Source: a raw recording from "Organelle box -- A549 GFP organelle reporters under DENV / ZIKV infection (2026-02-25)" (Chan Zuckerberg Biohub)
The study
Live A549 human lung adenocarcinoma cells, each well assigned one GFP-tagged organelle marker, were imaged in 3D on a spinning-disk confocal in two uninfected control wells, a Dengue virus well and a Zika virus well. The collection allows organelles and cell shape to be compared across these conditions.

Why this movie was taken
It is one of nine fields from the Zika well (D5) with the Golgi marker; fields may overlap and are not independent replicates. It was not chosen for what it shows. Left: GFP-tagged GOLGA2 (Golgi apparatus), maximum projection that may not span the full cell depth, gamma 0.7, fixed contrast; the brightest parts can saturate. Right: label-free phase of the same field, one plane. Only a minority of cells on this plate appear to carry the tag, and no channel reports which cells are infected. Four frames, at 0, 6, 12 and 18 h after the first; filming began a few hours after virus was added, dose not given. 0.352 µm per pixel. Cells can move, divide or detach unseen between frames. Bleaching, drift and focus are uncorrected.

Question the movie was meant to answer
In a well given Zika virus, do the GFP signal and the cells' shape, number or attachment change over 18 h, and if so, how and in which cells?

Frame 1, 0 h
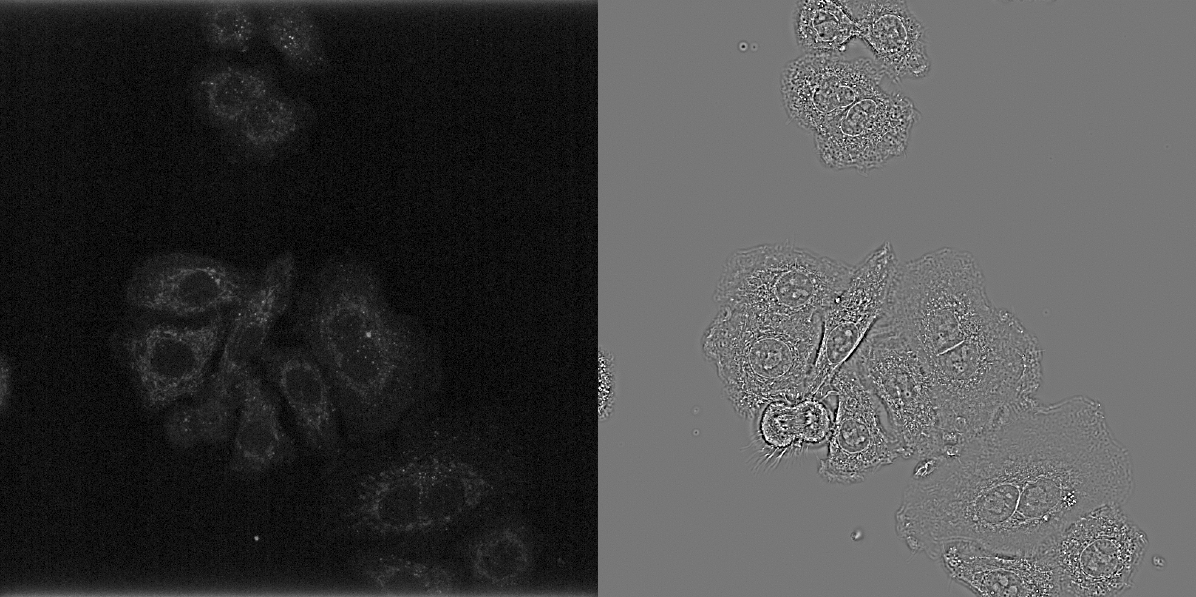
These are A549 lung epithelial cells, which grow as flat, adherent islands. GOLGA2 (GM130) is a cis-Golgi matrix protein that helps tether incoming vesicles and link stacks into a ribbon, normally gathered beside the nucleus and dispersed during mitosis. In other work, Zika virus replicates on remodelled ER membranes, and new virions mature as they pass through the Golgi. The experiment asks whether the Golgi, cell shape or attachment changes as infection could progress.

At this point the cells look healthy: most are well spread, with thin margins, clear nuclei and close contacts with neighbours. At the lower edge of the central island one rounded cell is dividing on its retraction fibres: two parallel bands of chromosomes lie about 10 µm apart and a furrow is pinching between them, so it is in late anaphase or telophase. The large spread cell in the neighbouring lower cluster holds two adjoining nuclei, and so does the large spread right-hand part of the island. Each is probably binucleate, though a hidden boundary is possible.

No cell shows a bright, compact Golgi ribbon. In uninfected wells, tagged cells carry a compact Golgi several times brighter, while their neighbours show the same fine perinuclear threads and scattered puncta as these cells do. The cells here are therefore probably untagged, and the threads look like mitochondrial and lysosomal autofluorescence. Slightly brighter strands beside one nucleus in the upper left of the island could be very weak label. The pattern cannot be read as Golgi fragmentation, and nothing here identifies infected cells.

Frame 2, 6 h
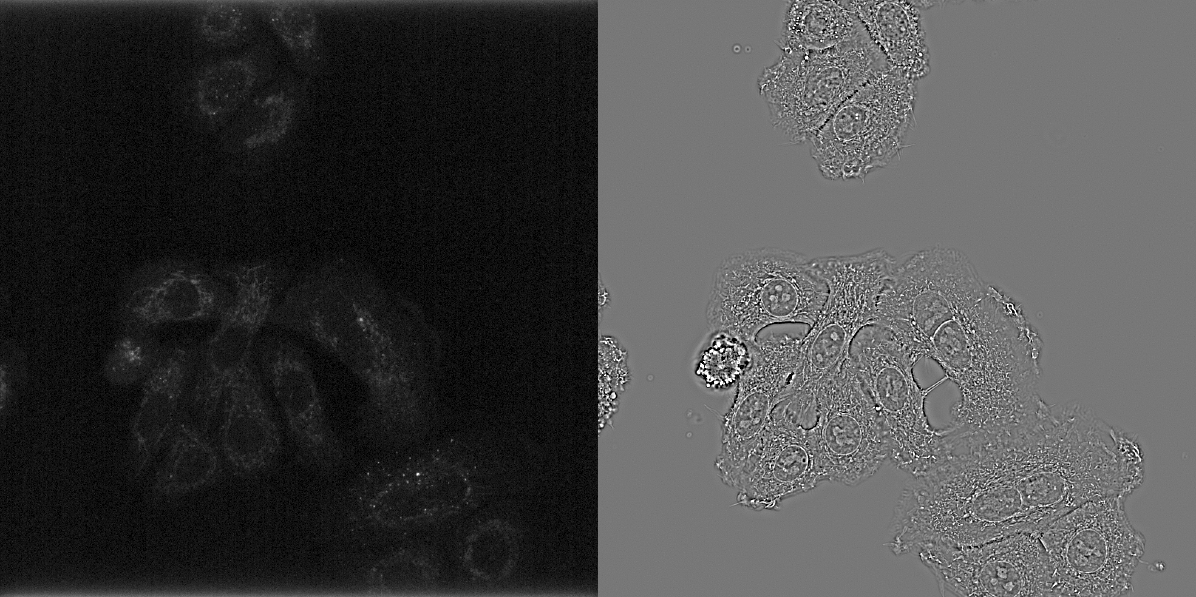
The island stays alive and motile, but one cell at its left edge has rounded into a coarse, blebbed mass. That surface suggests a dying cell rather than a smooth mitotic one. It is probably the spread cell that lay above the dividing pair, while the two daughters have flattened beside each other at the lower left, supporting the earlier reading of division. With no frames between, these identities remain inferred. Its brighter clump of signal may simply be cytoplasm gathered into a smaller, taller cell. Zika could cause such a death, but so could ordinary turnover.

Smooth, curved gaps have opened between several neighbours, one still spanned by thin tethers, as cells pull apart locally while remaining attached and spread. Ruffled margins on the large cells to the right suggest active actin.

The threads now look clearer in the formerly spindle-shaped cell, still resembling mitochondria. A juxtanuclear crescent in the upper cluster could be weak Golgi or clustered mitochondria, so Golgi remodelling remains unreadable.

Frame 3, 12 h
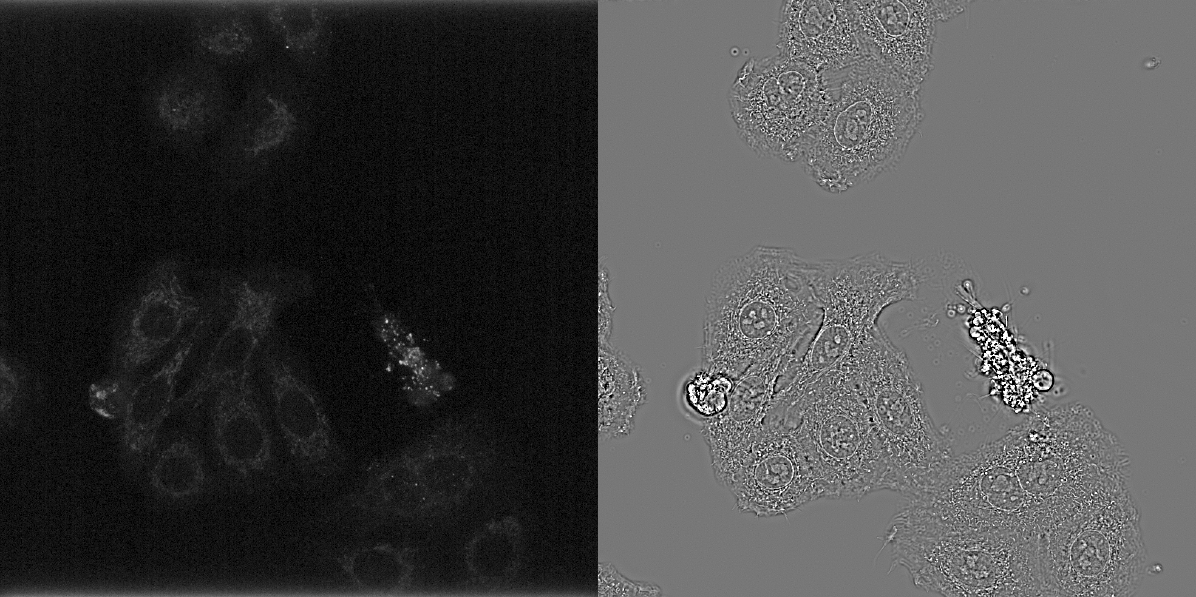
The island has lost its large spread right-hand part, which covered about 2,000 µm² and has collapsed into a narrow mass of blebs and vesicles of roughly 750 µm². The two nuclei that lay there are no longer discernible, so either one binucleate cell or two neighbours died. Fragmentation like this suggests apoptosis, in which caspase-cleaved ROCK1 is known to drive actomyosin contraction and blebbing (PMC11139034), though no death marker confirms it. Fine specks on the vacated substrate are probably membrane left behind as the cell pulled in. The tethered gap at 6 h may have been early withdrawal, and the ruffled edge I called active actin could have been too.

The puncta brighten, yet the total signal over the region is close to its 6 h value, so condensation of autofluorescent cytoplasm and lysosomes could account for it without any fragmented Golgi. The earlier dying cell has shrunk from about 22 to 19 µm across but is still attached.

The remaining island cells stay spread. The open gap beneath the upper-left cell has narrowed to shallow slits along the spindle-shaped cell. Death is therefore patchy: compatible with Zika, but not attributable to it without an infection marker. In one study, wild-type A549 cells given a low dose of Zika showed no loss of confluency over six days, whereas cells lacking RIG-I died by apoptosis (PMC7349056); the dose here is unknown.

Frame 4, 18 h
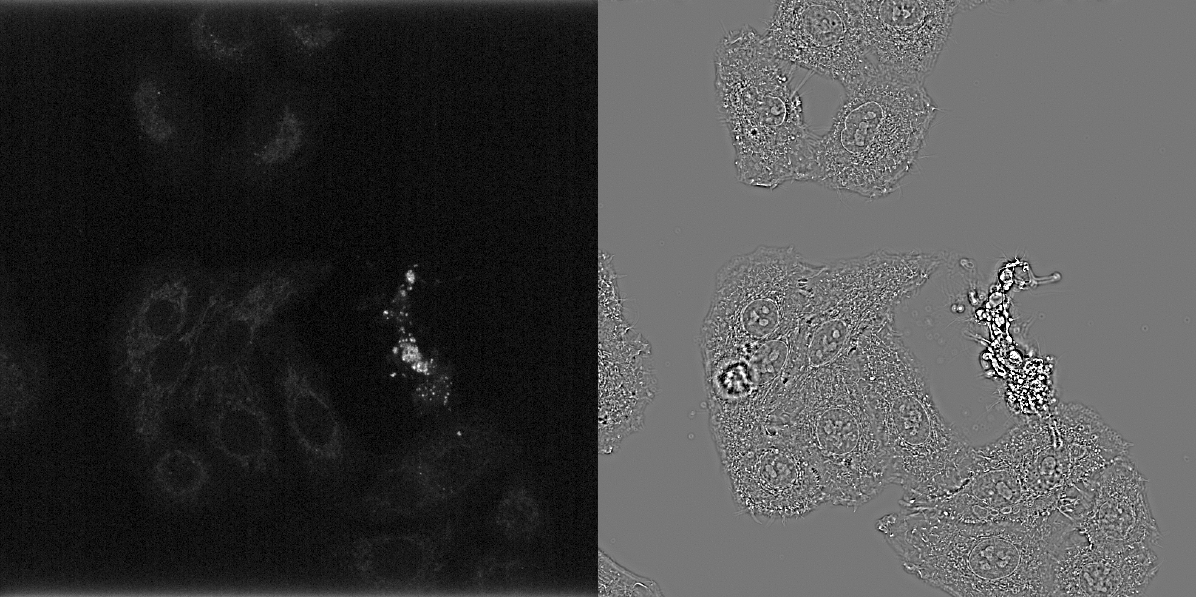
The surviving cells are still spread and attached, but they close over one death site and not the other. At the island's left edge, living cytoplasm now surrounds the small corpse, whose bright signal has fallen almost to that of its neighbours. Epithelial neighbours are known to engulf apoptotic remains, so this could be uptake, but the corpse looks out of focus while the nucleus beside it is sharp, so it may simply lie on top. Its contents could have leaked or been degraded, or it may sit outside the projected depth.

The larger dead mass has drawn out from about 50 to 65 µm into a chain of vesicles. Its total signal has risen by about half while living cells kept dimming, so condensation alone no longer explains it; autofluorescence is known to rise in severely stressed human cells (PMC6092379). It remains stuck down, its lower end against the neighbouring cluster. The island's upper-right cell extends a pointed protrusion toward the vacated area, but most of that ground is still bare.

The slits beside the spindle-shaped cell have closed, while a gap of about 180 µm² has opened in the upper cluster. In the lower cluster the cell with two nuclei has drawn in from its neighbours, leaving fibres across new clefts, and two smaller nuclei now lie where one cell lay; division or entry of a cell could explain that. Contacts are remodelling rather than failing everywhere. Faint perinuclear threads persist without a clear Golgi ribbon. Strong brightening stayed confined to dying cells; neither Golgi remodelling nor a Zika effect can be established here.

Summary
A549 cells hold their island together by spreading and by remaking contacts, and losses leave space that neighbours may occupy. At 0 h most cells were spread, and one rounded cell at the island's edge was in late anaphase or telophase. By 6 h its presumed daughters had flattened, one neighbour had become a blebbed mass, and gaps had opened between living cells. By 12 h the large right-hand part of the island had collapsed from about 2,000 to 750 µm² of vesicles, suggesting apoptosis of one binucleate cell or two neighbours. By 18 h this mass had drawn out further but stayed attached, with most of the vacated ground still bare, while living cytoplasm surrounded or lay beneath the smaller corpse. Gaps within the island closed as others opened in the upper and lower clusters.

GOLGA2 normally supports the Golgi ribbon, but these cells showed only faint threads and puncta, matching untagged cells in uninfected wells, where tagged Golgi is several times brighter. The signal is therefore probably autofluorescence. The strongest signals appeared in dying material: condensation could explain the first brightening, but the larger corpse's total signal rose by about half between 12 and 18 h. Living cells' signal fell by about a quarter over 18 h, and by 16–25% in three uninfected fields, so the dimming is not specific to this well; bleaching could explain it.

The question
Partly for shape, number and attachment; not for Golgi organisation or Zika's effect. Two patches of cells died: one at the left edge (6 h) and one on the right (12 h). Both corpses remained attached, and most other cells stayed spread through 18 h. A division, one extra nucleus of uncertain origin in the lower cluster and cells crossing the field edge prevent a reliable net count. Bright GFP-channel puncta developed in the right-hand corpse (12 and 18 h), whereas the smaller corpse lost its bright signal by 18 h. Two other fields of this Zika well also contain blebbed corpses, and in one, which likewise lacks tagged Golgi, they brighten; three uninfected fields from two wells show at most small debris. This is suggestive only: the fields are few, may overlap, differ in cell density and come from a single Zika well with no infection marker. Virus-induced death is not established.

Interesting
1. Two separating cells in the upper cluster carry juxtanuclear crescents on the sides of their nuclei away from the gap (18 h); the right-hand crescent was already present at 6 and 12 h. They are far dimmer than tagged Golgi, so clustered mitochondria are likelier. This could reflect organelle polarity toward their free edges. Low confidence; test with Golgi, mitochondrial and centrosome markers and frequent imaging.

2. Living cytoplasm came to surround the small corpse between 12 and 18 h. Neighbours may be engulfing it, or merely spreading beneath it, as its blurred outline could suggest. The association is clear, uptake uncertain; test with membrane and acidification reporters in 3D, and by blocking Rac.

3. A tethered gap at 6 h preceded collapse of the adjoining right-hand part by 12 h. Loss of adhesion may precede death, but other gaps closed without it. Low to moderate confidence; test with minutes-scale imaging of E-cadherin, caspase and infection reporters in infected and control wells, with and without caspase inhibition.

